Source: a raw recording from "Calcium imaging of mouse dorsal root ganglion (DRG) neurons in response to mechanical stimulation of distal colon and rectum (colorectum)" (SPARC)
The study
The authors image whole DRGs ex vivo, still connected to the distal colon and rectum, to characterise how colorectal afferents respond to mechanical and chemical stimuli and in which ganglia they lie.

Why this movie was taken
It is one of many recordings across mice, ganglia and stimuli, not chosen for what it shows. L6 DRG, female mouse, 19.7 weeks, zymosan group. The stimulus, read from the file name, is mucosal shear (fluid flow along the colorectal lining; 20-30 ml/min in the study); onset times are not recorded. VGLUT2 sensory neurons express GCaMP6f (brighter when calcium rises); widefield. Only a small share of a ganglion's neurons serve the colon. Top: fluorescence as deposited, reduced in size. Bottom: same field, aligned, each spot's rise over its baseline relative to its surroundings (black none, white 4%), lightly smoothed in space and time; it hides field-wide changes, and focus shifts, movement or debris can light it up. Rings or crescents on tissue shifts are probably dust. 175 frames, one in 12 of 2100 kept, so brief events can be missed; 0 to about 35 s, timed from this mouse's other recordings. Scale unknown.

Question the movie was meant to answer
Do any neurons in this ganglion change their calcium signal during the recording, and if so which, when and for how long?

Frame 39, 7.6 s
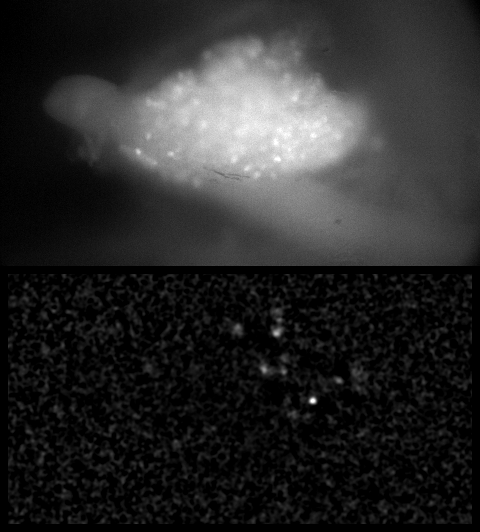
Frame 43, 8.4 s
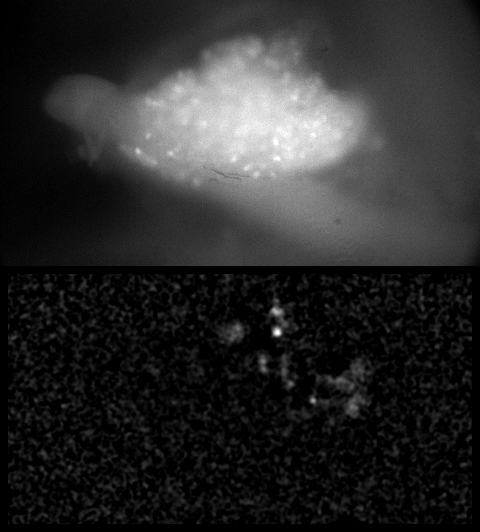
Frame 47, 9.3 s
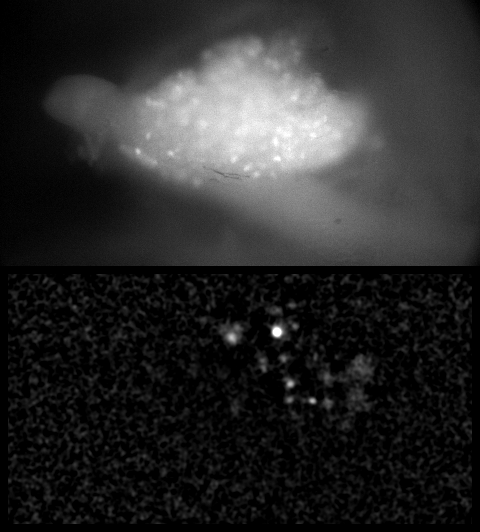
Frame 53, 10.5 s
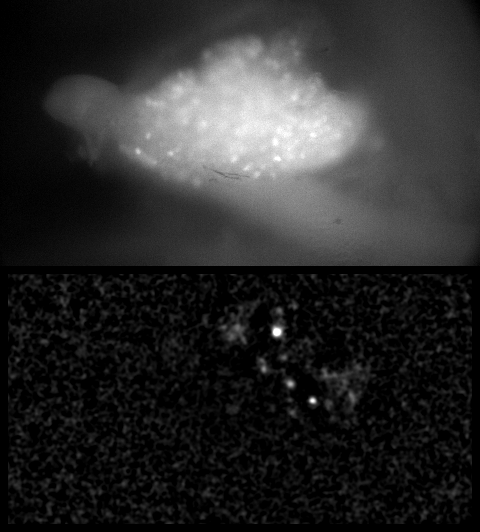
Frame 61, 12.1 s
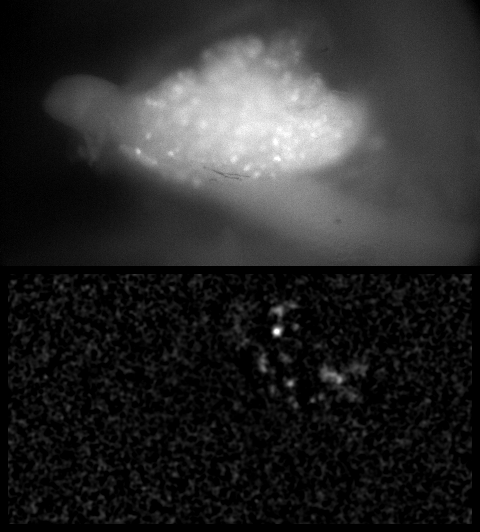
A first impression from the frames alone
One neuron jumps at the probable flow onset, adapts, then restarts about 2 s after the ganglion slips back. Seen: the soma is weakly raised from about 6.2 s, climbs steeply within a few frames of the 8.1 s jolt, peaks near 13% and declines over about 8 s. It is active again from about 32.8 s to the end, in the same place in the close-ups. Known: some gut mechanoreceptors adapt to a held stimulus, and some afferents fire again on release. Inference: this could be a flow afferent with an ON phase, adaptation and a delayed OFF or after-discharge. The roughly 2 s delay argues against a simple mechanical OFF response and would fit slow rebound, fluid draining from the lumen, or a contraction after flow. Chance spontaneous firing remains possible, because the cell was active before the jolt.

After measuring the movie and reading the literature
Flow-triggered neuron adapts; its late restart is unrepeated
One sensory neuron brightened within about half a second of the probable start of fluid flow through the gut and faded over about 10 seconds in both of 2 flow recordings, but it brightened again after the probable end of flow in only 1 of the 2, and it had made a similar rise before flow began.

The limits come first. No valve times or lumen pressure are deposited, so flow on and off are inferred, and everything below concerns one cell in one ganglion of one zymosan-group mouse.

The neuron behaves as the first reader described. After independent motion correction it creeps up by 3-4% from 6.2 s, climbs steeply within about 0.4 s of a tissue jolt at 8.1 s, and peaks 11% over its surroundings (13% in raw brightness). It fades with a time constant near 5 s, is quiet by 19 s, and rises again by 3-4.5% from about 32.7 s to the end. Both the peak and the late rise are soma-sized and exceed every random tissue position tested in that movie. The raw panel shows them too, so the processing of the lower panel did not create them. Keeping one frame in 12 hides single spikes and limits timing to 0.2 s.

The ON response and its decay occur in 2 of 2 flow recordings. In the second, a separate run, the same soma rises 0.2-0.4 s after the jolt, to 6-7%, and fades over 11 s, near linearly. A larger jolt at 11.4 s there produced no rise, which speaks against movement.

The restart occurs in 1 of 2. After the probable offset in the second run the soma darkens by 4-5% and stays down. The cell also rose before flow in the main movie, and during flow in the other. Two such rises in about 50 s make a chance start in the last five seconds roughly 15-30% likely. Spontaneous firing is the most economical reading (about 70%). Against it, this was the strongest local rise in the ganglion at that time, and after the last distension release in another file the signal stays high for seconds. The 2 s delay is not secure: movement places the end of flow at 30.2 s, but a brightness drop falls at 32.4 s.

Distension raised the signal in only 4 of 8 steps, with different thresholds in the two runs and more tissue shift, so the afferent class is undecided.

Flow-responding L6 neurons are published by this group. The passages read do not treat decay during flow or events at offset, and the later paper band-passed shear signals at 0.3-5 Hz, which would suppress both. Adaptation of gut afferents to distension is known. What is left is small: a reproducible, roughly ten-second flow-onset response in one soma. Declining firing as its cause is inferred. Repeated flow trials with recorded valve times and at least 15 s after offset would settle the restart.

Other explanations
(1) Delayed OFF, rebound or after-discharge tied to offset: for - soma-localised, shortly after the slip, strongest local rise then; if flow really ended at the 32.4 s brightness drop it would be a prompt OFF response and the 2 s delay would vanish. Also for prolonged firing: after the last Lyr2 distension release the signal stays near 6% and only falls to 4.9% over 4 s. Against - restart in 1 of 2 flow runs, opposite sign in the other, similar rise before flow. About 13%. (2) Response to a gut contraction or draining fluid: not testable without pressure; could also explain the 6.2 s rise. About 14%. (3) Movement or focus artefact: soma-sized, beats all random tissue positions in the main movie, local sharpness near flat. About 3%. Focus is only judged by sharpness, so the slow fall in Lyr1 could be partly focus. (4) Light from the neighbour at (287,65): active 17-24 s, silent at 9 s and at the end; rejected. (5) Indicator kinetics alone: PMC6513768 gives return to baseline in 1-2 s, so the 5 s decay suggests continued, declining firing, though summation may contribute; adaptation of spiking is inferred. (6) Pure flow receptor: the soma also rises in distension, but in only 4 of 8 steps compared with the gap before (+4.1, +2.6, +3.6, +5.4%; the others +0.7, -0.4, 0.0, +0.6%), not with a consistent threshold between the two runs, and with up to 1.3 px tissue shift. Its class is therefore undecided.

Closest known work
PMC6513768 (opened in passages), nearest: same preparation, L6, luminal shear; 29% mucosal and 18.4% muscular-mucosal afferents; Fig 3C is captioned as a typical shear response. Same: flow-activated L6 somata. Differs: no account of decay during flow or of the offset in the passages read. PMC7991386 (opened): same stimulus and indicator, as above. PMC6288476 (opened in passages): colorectal afferents differ in how fast they adapt to held distension; differs: distension, not flow. PMC11017743 (opened in passages): spontaneous DRG soma calcium activity, 10% of neurons in controls and about 32% after CFA; differs: L4, in vivo, skin inflammation. PMC3791392 (opened in passages): maintained stretch gives maintained discharge in rectal endings; differs: stretch, nerve endings. Left as new: only a time course for one flow-responding soma in 2 runs. Two searches for OFF/rebound responses showed no direct match in titles and openings; a limited search.

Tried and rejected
Motion/focus: two registrations, local registration, regression on shift, local sharpness, random-position null. Bleed-through from the neighbour. Same run filmed by two cameras. Population OFF burst: onsets after the offset transition 0 in the main movie and 4 in Lyr1 (0.015 per ROI per s against 0.026 in late flow), so none seen; but that detector finds the ON responses and misses this cell's slow late rise, and it cannot see the last second. Slow-rise detector: 7 of 64 and 8 of 52 active ROIs make a rise of 2% or more during late flow; it gives this cell's late rise only 1.78%, below its cut, because the window runs off the end, so its post-flow zero is not informative. A detector with shorter windows finds the late rise (2.7%, centred near 33.5 s) but merges the 6.2 s rise with the ON response. The 2,100 full-rate frames were not available, so spikes could not be counted.

